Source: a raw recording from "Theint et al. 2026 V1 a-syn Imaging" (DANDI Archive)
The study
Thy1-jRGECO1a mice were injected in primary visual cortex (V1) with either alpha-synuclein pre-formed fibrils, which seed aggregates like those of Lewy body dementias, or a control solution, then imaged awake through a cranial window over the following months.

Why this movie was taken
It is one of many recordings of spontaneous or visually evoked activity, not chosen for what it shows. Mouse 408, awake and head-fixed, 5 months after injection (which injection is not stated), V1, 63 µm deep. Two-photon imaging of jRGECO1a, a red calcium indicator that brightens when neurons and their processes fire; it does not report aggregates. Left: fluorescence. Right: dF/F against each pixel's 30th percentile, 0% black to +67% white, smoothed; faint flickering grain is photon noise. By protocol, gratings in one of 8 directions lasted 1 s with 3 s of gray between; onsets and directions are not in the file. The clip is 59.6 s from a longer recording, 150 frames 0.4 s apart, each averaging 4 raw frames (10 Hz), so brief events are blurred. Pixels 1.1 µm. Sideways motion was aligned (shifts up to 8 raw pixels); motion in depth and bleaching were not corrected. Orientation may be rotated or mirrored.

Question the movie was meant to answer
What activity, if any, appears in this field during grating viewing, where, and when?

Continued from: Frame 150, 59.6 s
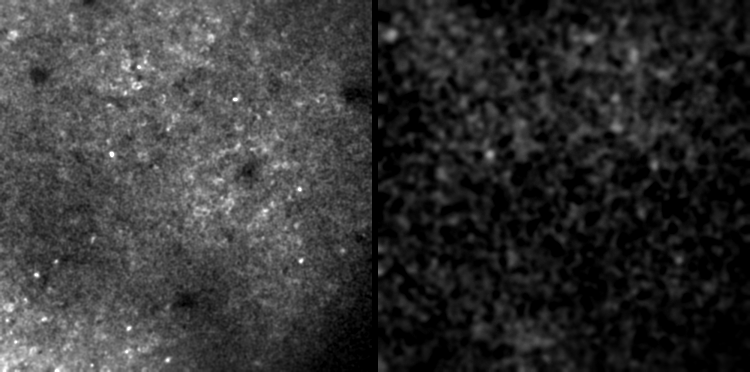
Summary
Pyramidal neurons in superficial V1 integrate local, visual and feedback input. When they spike, calcium enters and jRGECO1a brightens, then fades within a few hundred milliseconds. Most active sites here are about 10 µm wide and many have dark centres, so they are mainly cell bodies, probably at the top of layer 2, set in neuropil.

From a quiet start, small groups of cells fired briefly at changing places, and many recurred. Broad volleys of more than ten cells came at 12.0–12.4, 29.2, 41.2–41.6 and 45.2 s. Strong single-cell events came between, as at 34.4 s. Most ended within about a second. A cell just below the central gap and the lower-left-edge cell stayed active from 50.8 to 51.6 s, probably through continued spiking. A nearly synchronous lower-edge trio fired at 58.4 s, and the field was almost quiet by 59.6 s. The neuropil rose and fell by up to about a tenth, partly in a regular 4 s cycle. Between about 35 and 40 s the fine structure changed lastingly and much of the field, especially its upper part, became about a tenth brighter, probably through a small change of depth; this lifts later dF/F there.

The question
The movie largely answers this. Activity consists of brief calcium transients in scattered, partly recurring cells, especially in the upper-left cluster, around the central gap and along the lower-left edge, plus field-wide neuropil waves. Much of it is timed by a 4 s cycle, matching 1 s gratings with 3 s of gray. The neuropil's strongest rhythm is 4.0 s, with similar timing in both halves of the movie, and about 60 of the 150 most active spots are phase-locked where about 8 would be expected by chance. Recordings of two other mice viewing gratings show the same rhythm; this mouse in front of a black screen, four months earlier, does not. Each cell joins only some cycles, as direction-tuned or unreliable neurons would. Which phase marks grating onset, and which directions drive each cell, cannot be told without stimulus times. Events off the beat, such as the neuropil rise at 21.2 s, are probably spontaneous or arousal-related.

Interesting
1. Two groups of cells prefer different phases, about 1.6 s apart. A cell right of the central gap fired at about 2.8, 11, 23, 43 and 55 s, while its neighbour just below fired at about 9, 13, 29 and 45 s. They could respond to grating onset and to its offset or aftermath. Confidence in two phases is high, in their meaning low. Recorded stimulus times would settle it.

2. Some cells repeatedly fire together: the one just below the central gap and the lower-left-edge cell did so near 19, 31 and 51 s. They probably share a direction preference. I am moderately confident. Aligning many trials to grating direction would test it.

3. Within the cycle the upper neuropil tends to recover before the lower, clearest near 41, 44 and 52 s, and the lower field swings more. Small puncta keep their contrast through these swings, so depth movement is unlikely to be the main cause. Regional synaptic drive, perhaps retinotopic, would fit; confidence is moderate. Retinotopic mapping, with running and pupil recorded and a calcium-insensitive fluorophore imaged alongside, would separate these.

